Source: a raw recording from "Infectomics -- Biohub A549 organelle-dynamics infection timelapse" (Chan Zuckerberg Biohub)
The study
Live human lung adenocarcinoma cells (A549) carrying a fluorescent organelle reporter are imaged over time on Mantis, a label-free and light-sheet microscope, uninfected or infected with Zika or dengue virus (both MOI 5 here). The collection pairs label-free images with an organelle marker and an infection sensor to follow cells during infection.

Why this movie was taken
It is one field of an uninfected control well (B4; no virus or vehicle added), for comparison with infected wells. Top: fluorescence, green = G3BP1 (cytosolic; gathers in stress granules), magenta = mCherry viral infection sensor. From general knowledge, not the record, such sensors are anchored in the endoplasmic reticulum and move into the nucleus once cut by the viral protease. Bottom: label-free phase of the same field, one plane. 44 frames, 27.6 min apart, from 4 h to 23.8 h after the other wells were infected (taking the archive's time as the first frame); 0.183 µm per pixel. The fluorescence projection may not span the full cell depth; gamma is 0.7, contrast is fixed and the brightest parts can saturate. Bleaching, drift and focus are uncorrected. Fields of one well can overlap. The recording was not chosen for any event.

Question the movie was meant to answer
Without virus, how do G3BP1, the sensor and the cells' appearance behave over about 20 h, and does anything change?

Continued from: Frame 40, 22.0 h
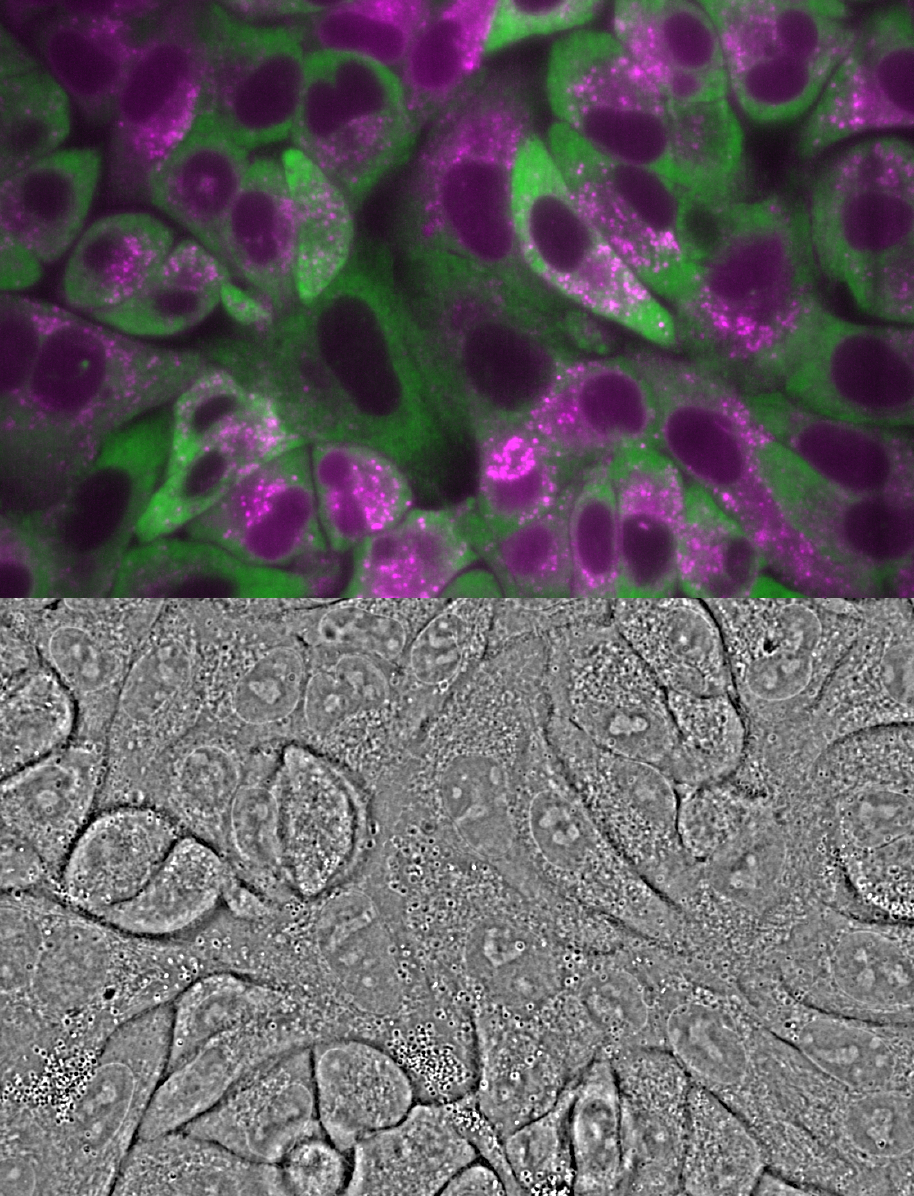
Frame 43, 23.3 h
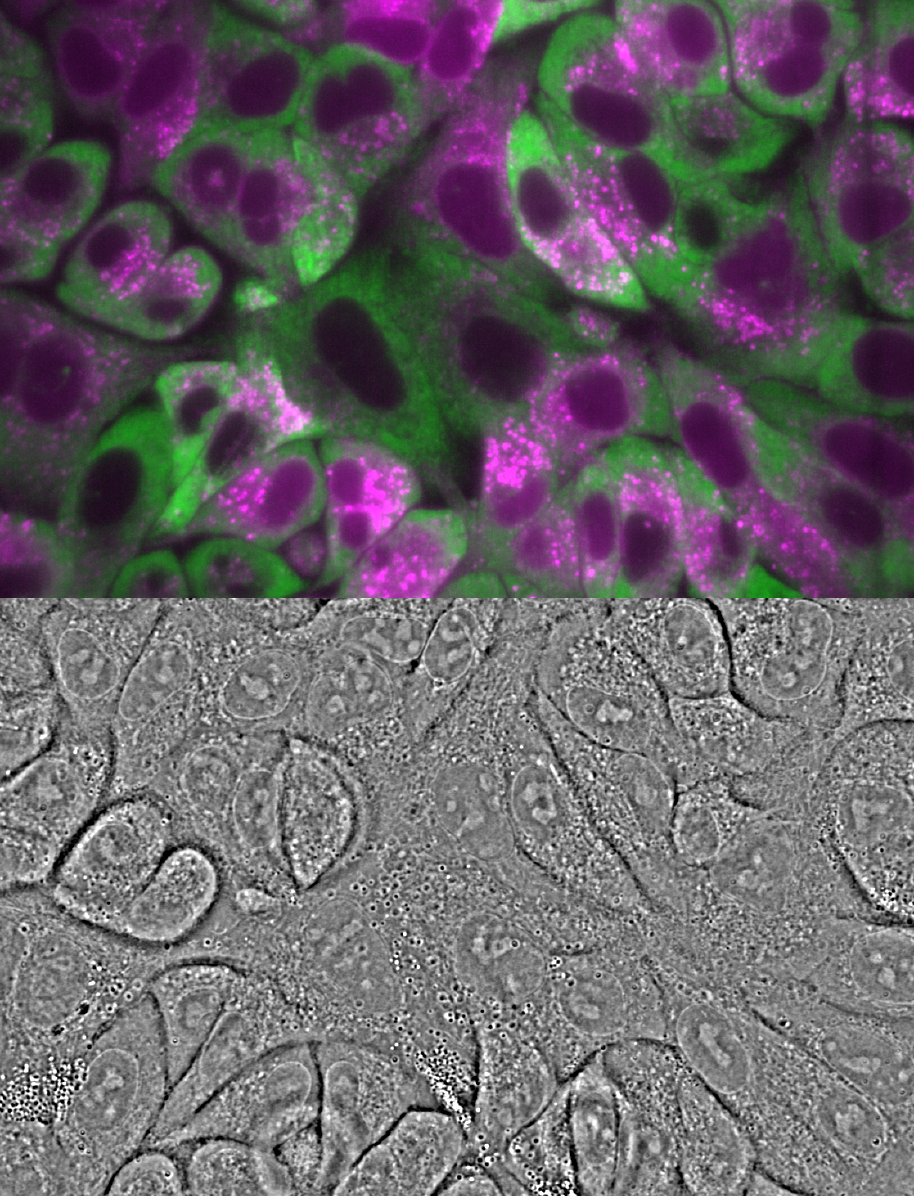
The control sheet is still dividing, with one probable division at the lower edge. A spread G3BP1-rich cell rounds up by 22.9 h, and two small rounded cells occupy its place by 23.3 h. No plate is resolved and the pair is partly out of view.

In the recently divided pair above it, the right daughter's cleft deepens until the nucleus appears as two lobes around massed sensor puncta. Unlike the earlier lobed nucleus, this one has not remodelled, so indentation or faulty reassembly remains possible. The unequally supplied daughter's puncta cap loosens into a broader cluster, but the imbalance with its sister persists.

The small pair at left remains undivided as a deep notch opens between its cells. Beside it, a G3BP1-containing process compacts into a phase-bright body, probably a retraction remnant. The elongated G3BP1-rich cell right of centre blunts its lower tail, consistent with active retraction.

Distinct stress granules remain absent, and nuclear mCherry shows no broad rise.

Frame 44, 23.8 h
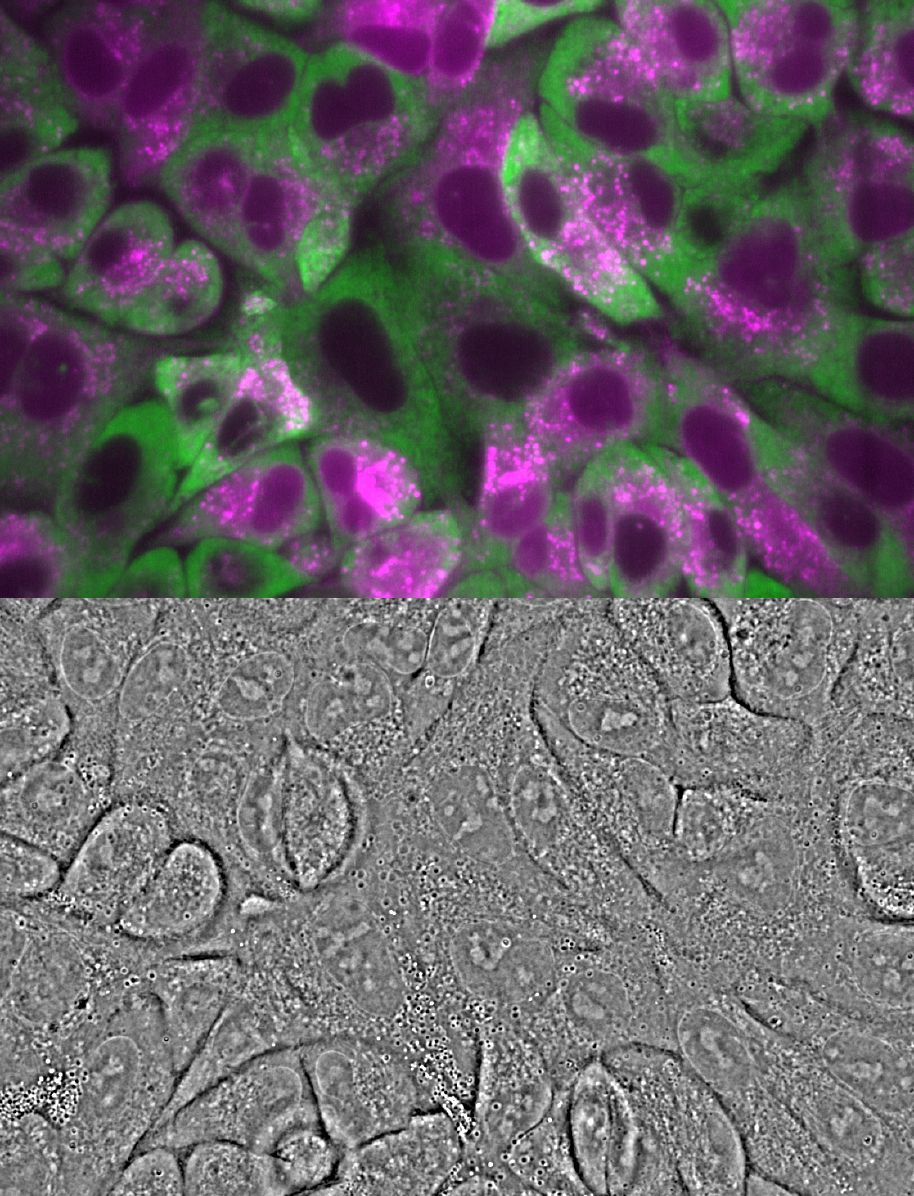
The control ends as a proliferating, unstressed sheet. G3BP1 remains diffuse, without distinct stress granules, and nuclear mCherry shows no broad rise. Thin cells gain G3BP1 signal while the oval G3BP1-rich cell narrows in fluorescence but keeps its phase outline, again fitting a lower imaged layer.

In the puncta-rich right daughter, the two nuclear lobes now look joined beside the sensor mass. This favours one indented nucleus over two separate ones, although the depth shift may have revealed the connection. In a small cell at lower left, a G3BP1-containing spot interrupts the nuclear area, probably cytoplasm in a nuclear fold rather than a stress granule.

The small pair at left closes most of its notch in phase, another reversible change in tension or adhesion. At the lower edge, one cell of the probable new pair shows a clearer G3BP1-poor nuclear area, supporting post-mitotic recovery. The small rounded body beside it, there since 4.0 h, was squeezed into a wedge at 23.3 h and is round again, still granular in phase and holding sensor puncta; it has lasted 20 h without visible lysis, and what it is remains unclear.

Across 20 h, division and depth shifts, not stress, dominate the baseline.

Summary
These A549 cells form a nearly closed epithelial sheet that crawls, reshapes and proliferates. G3BP1 stays diffuse in the cytoplasm and out of nuclei from 4.0 to 23.8 h, with no distinct stress granules even in rounded mitotic cells.

At least a dozen divisions can be followed, from 7.2 to 21.0 h, with others probable. A spread cell retracts into a sphere and loses its nuclear outline, sometimes showing a metaphase plate (6.8, 13.7 h). It splits within roughly half an hour to an hour, then flattens and re-forms its nuclei. Several divisions cluster at 14–17.5 h.

Diffuse nuclear mCherry disappears from nuclei at mitotic entry and returns as daughter nuclei re-form, probably by re-import. Sensor puncta, probably lysosomes or related compartments, scatter or flank the chromosomes, then gather beside the new nuclei. Other cells round and elongate without dividing, probably through changing cortical tension and adhesion. No lysis is clearly seen; even the small rounded body at the lower edge lasts throughout.

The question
Largely answered for this field. Without virus, G3BP1 shows no distinct granules in any reviewed frame. The sensor is not silent: nuclear mCherry, well above cells lacking the sensor, and bright puncta exist at 4.0 h and persist at 23.8 h. Yet nuclear mCherry stays near 0.7 of the level around the nucleus in the typical cell throughout, and in another field of this well. In one dengue-infected field that ratio climbs from about 0.6 to above 2 by 15.5 h and near 3 by the end, so a broad rise would have been seen. Puncta do not become more numerous.

What changes is the cell cycle: 6.8–7.7, 13.7–15.1 and 19.2–20.1 h show cells rounding and dividing, and some of them losing nuclear mCherry. The 15.1–16.0 h fluorescence changes fit depth shifts. Mean G3BP1 falls by about 30% by 17 h and partly recovers, while mCherry dips and ends about 15% above its start; the two mostly rise and fall together from frame to frame, so focus or illumination contributes. Brief or small granules remain unresolved, and fields of one well are not independent replicates.

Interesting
1. Mitosis resets nuclear mCherry (19.2–22.0 h), so infection calls could be wrong around division. The timing is fairly certain; cleaved sensor as its source is a guess, since mCherry alone forms puncta and enters nuclei in uninfected HeLa cells [PMC13399571]. A chromatin marker, a cleavage-resistant sensor and blots would test this.

2. Sensor compartments can be inherited unequally (roughly tenfold in the pair followed from 21.0 to 23.8 h), and a puncta mass sits in a deep nuclear cleft in the right daughter of the 20.1 h division. Partitioning bias is likely; obstruction of nuclear reassembly is speculative, since another daughter's cleft closed by 11.8 h. LAMP1 and lamin markers in full-depth stacks, plus altered organelle clustering, could test both.

3. The G3BP1-rich oval cell never visibly divides in 20 h, yet repeatedly rounds, bends and regrows pointed ends. It may be arrested, slow-cycling or partly lifted by crowding; active reshaping argues against early death. I am confident it reshapes, but not why it stays undivided. A FUCCI cell-cycle reporter, viability dye, depth stacks and lower plating density would separate these.

